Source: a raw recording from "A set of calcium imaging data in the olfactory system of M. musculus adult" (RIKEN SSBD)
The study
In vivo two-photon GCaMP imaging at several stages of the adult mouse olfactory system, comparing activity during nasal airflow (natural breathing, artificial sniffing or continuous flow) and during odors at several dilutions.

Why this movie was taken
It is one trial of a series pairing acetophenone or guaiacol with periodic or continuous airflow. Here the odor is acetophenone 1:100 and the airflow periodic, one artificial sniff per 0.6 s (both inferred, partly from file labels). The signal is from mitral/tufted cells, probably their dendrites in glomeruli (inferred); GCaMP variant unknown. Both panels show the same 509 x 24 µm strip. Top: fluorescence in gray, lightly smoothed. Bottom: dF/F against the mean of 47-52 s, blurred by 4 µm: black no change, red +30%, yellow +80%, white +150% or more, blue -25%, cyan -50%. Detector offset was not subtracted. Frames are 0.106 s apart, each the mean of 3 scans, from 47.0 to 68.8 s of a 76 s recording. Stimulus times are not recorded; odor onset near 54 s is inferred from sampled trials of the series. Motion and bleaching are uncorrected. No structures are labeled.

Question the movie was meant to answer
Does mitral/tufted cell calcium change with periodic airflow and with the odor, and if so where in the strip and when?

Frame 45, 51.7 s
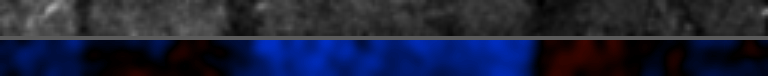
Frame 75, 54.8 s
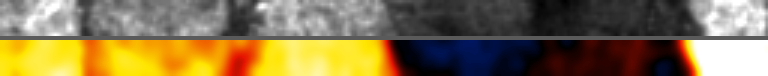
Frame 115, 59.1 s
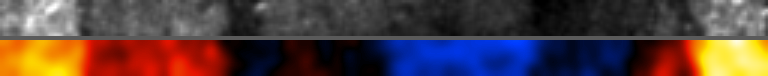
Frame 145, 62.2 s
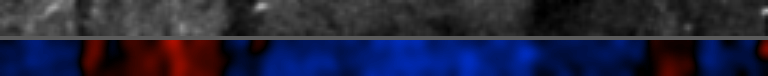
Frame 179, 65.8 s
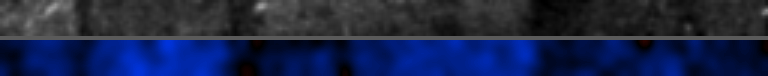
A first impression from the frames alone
Two distant sites share one unusual response programme: opposite sniff phase to the strongly driven tufts, an after-response, then a low. Seen: at 59.1 s the far patch and far end are high while the neighbouring patch and narrow site are relatively low. At 59.4 s the relation reverses at both sites. Both stay raised at 61.3 s, after the far patch and far end have fallen to baseline or below. Both lose their excess near 62.6 s and are then among the lowest sites. The notes gave the neighbour's antiphase and the shared after-response, but not that the narrow site also appears antiphase, which makes a common response class. Inference: slow sensory neurons or slow odor clearance could cause the lag and the tail. Alternatively, inhibition from strongly driven glomeruli on each sniff, released when they fall silent, would explain both the antiphase and the brief rise at 61.2 s. The narrow site's phase rests on a few displayed frames.

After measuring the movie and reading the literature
Two sites share an after-response, not sniff phase
Two spots in one mouse's smell centre stay active about a second after the odor response ends at the strongest spots and then dip, but they start differently and peak at different moments of each sniff, so they do not share one full response programme.

The tests that would settle cause (local GABA block, axon and dendrite imaged together, recorded valve times) cannot be run on these files. What follows concerns timing only, in one field: four acetophenone and two guaiacol trials.

Mitral and tufted cells of different glomeruli often peak at different moments of a sniff. The first reader proposed that two distant sites, a patch beside the far-left tuft and a narrow site near the right end, share one programme: opposite sniff phase, an after-response, then a low. The displayed frames are as described.

The later part holds. In 4 of 4 acetophenone trials both sites fall to half at about 61.5-62.4 s, against 60.5-60.65 s at the strong sites, with or without smoothing. Both end at 0.72-0.84 of baseline against 0.91-1.11. That low is not exclusive: the gap ends at 0.82-0.87.

The earlier part does not hold. The narrow site peaks 0.10-0.25 s after the far end in 28 of 28 cycles: late, not opposite. The neighbour is within 0.06 s of a half cycle in 6 of 7 cycles in this movie, in 3 of 7 in its repeat, and leads the end slightly in 14 of 14 continuous-airflow cycles. Narrow and neighbour differ by 70 and 103 degrees in periodic airflow and are nearly opposite in continuous airflow. The neighbour is near its maximum on the first sniff, whereas the narrow site has not risen at the far end's first peak in 4 of 4 trials.

Two cautions. With no stimulus trace, phase is only relative: against the right middle patch the neighbour barely changes with airflow mode and the narrow site does. The neighbour's drift over the odor is real against the far patch in 2 of 2 periodic trials but small in continuous ones.

Motion, scatter and local background cannot produce the difference. The 0.106 s frame averaging limits single-cycle timing, but the same measure puts the far patch within 0.05 s of the end in 28 of 28 cycles.

In guaiacol the roles change: the neighbour is prompt, the narrow site barely responds, and the far patch becomes slow and outlasting. I infer site- and odor-specific timing. Whether late input, inhibition or residual odor causes the lag and tail is untested.

Diverse latencies and post-odor responses are published; the likely source, Iwata 2017, could not be opened. What remains is a correction: a shared tail need not mean a shared phase.

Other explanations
1. One programme at both sites (first reader), about 5%. For: half-falls overlap and lows are similar in 4 of 4. Against: onset and phase differ in 4 of 4. The reader's refutation clause asked for differing phase and decay: phase differs, decay does not, so it is met for phase only.

2. Sniff-by-sniff inhibition from strongly driven glomeruli, released at offset, about 30% as a contributor; untested. For: the right middle patch falls below baseline during odor; narrow dips slightly at the first end peak in the two continuous trials (-0.013, -0.017; sd 0.006); the after-response starts as the end falls. Against: the end's modulation falls from 0.171 to 0.095 in trial 76 while narrow's goes from 0.030 to 0.027, though the far patch could be the inhibitor; the neighbour is strongly excited on the first sniff.

3. Slow clearance or residual odor, about 40% as a contributor to the tail; untested. For: two further sniff-locked peaks in 2 of 2 periodic trials. Against: a bump also occurs in 2 of 2 continuous trials, and the strong sites stop promptly.

4. Scattered light, motion or averaging, below 3%. No rise at narrow when the end first peaks; subtracting local background up to twofold changes phase by at most 18 deg; motion at most 0.3 µm.

5. Mixed early and late cell types in one region, for example tufted and mitral dendrites: plausible for the neighbour, untested.

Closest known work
Nearest opened: PMC13066794 (passages). Mitral/tufted glomerular dendrites show ON and OFF responses that are anticorrelated after odor offset. Same: activity after the odor that differs by glomerulus. Differs: nearly exclusive ON and OFF ensembles, and no sniff phase in the passages read.

PMC6597857 (passages): artificial inhalation; mitral/tufted latencies and durations more diverse than sensory input, with feedforward inhibition proposed for late responses. Same: late responders. Differs: 0.25 Hz inhalation.

PMC8059884 (passages): glutamate drive to mitral/tufted dendrites is facilitating, adapting, suppressive or slowly returning by glomerulus and odor. Same: slow build-up and slow return. Supports an input origin.

PMC8578712 (passages): blocking GABA-B or ionotropic glutamate receptors leaves inhalation-linked glutamate dynamics largely unchanged. Concerns input, not calcium output.

PMC3610170 (passages): offset responses can follow sniff bursts in awake mice; here airflow is imposed.

Iwata 2017 (no PMC id, not opened): likely source.

Left as possibly new: only that a shared after-response and low went with different sniff phases at two sites, in 4 of 4 trials of one field.

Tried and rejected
Withdrawn after a check: that airflow mode shifts the neighbour and not the narrow site, since this reverses when the right middle patch is the reference. Withdrawn: a 55-65 deg neighbour drift in continuous airflow, mostly drift of the far end.

Scatter regression with 0.1-0.3 of the end moves narrow to 128-152 deg, nearer antiphase and so in favor of the first reader; but measured scatter is 0.002 or less, so this over-corrects.

Low as a mark of late sites: not specific. In guaiacol the prompt neighbour (0.78, 0.86) and the dim stretch (0.55, 0.64) also end low, and the gap falls in acetophenone.

Line versus rotation: not decisive. Saturation and motion rejected.

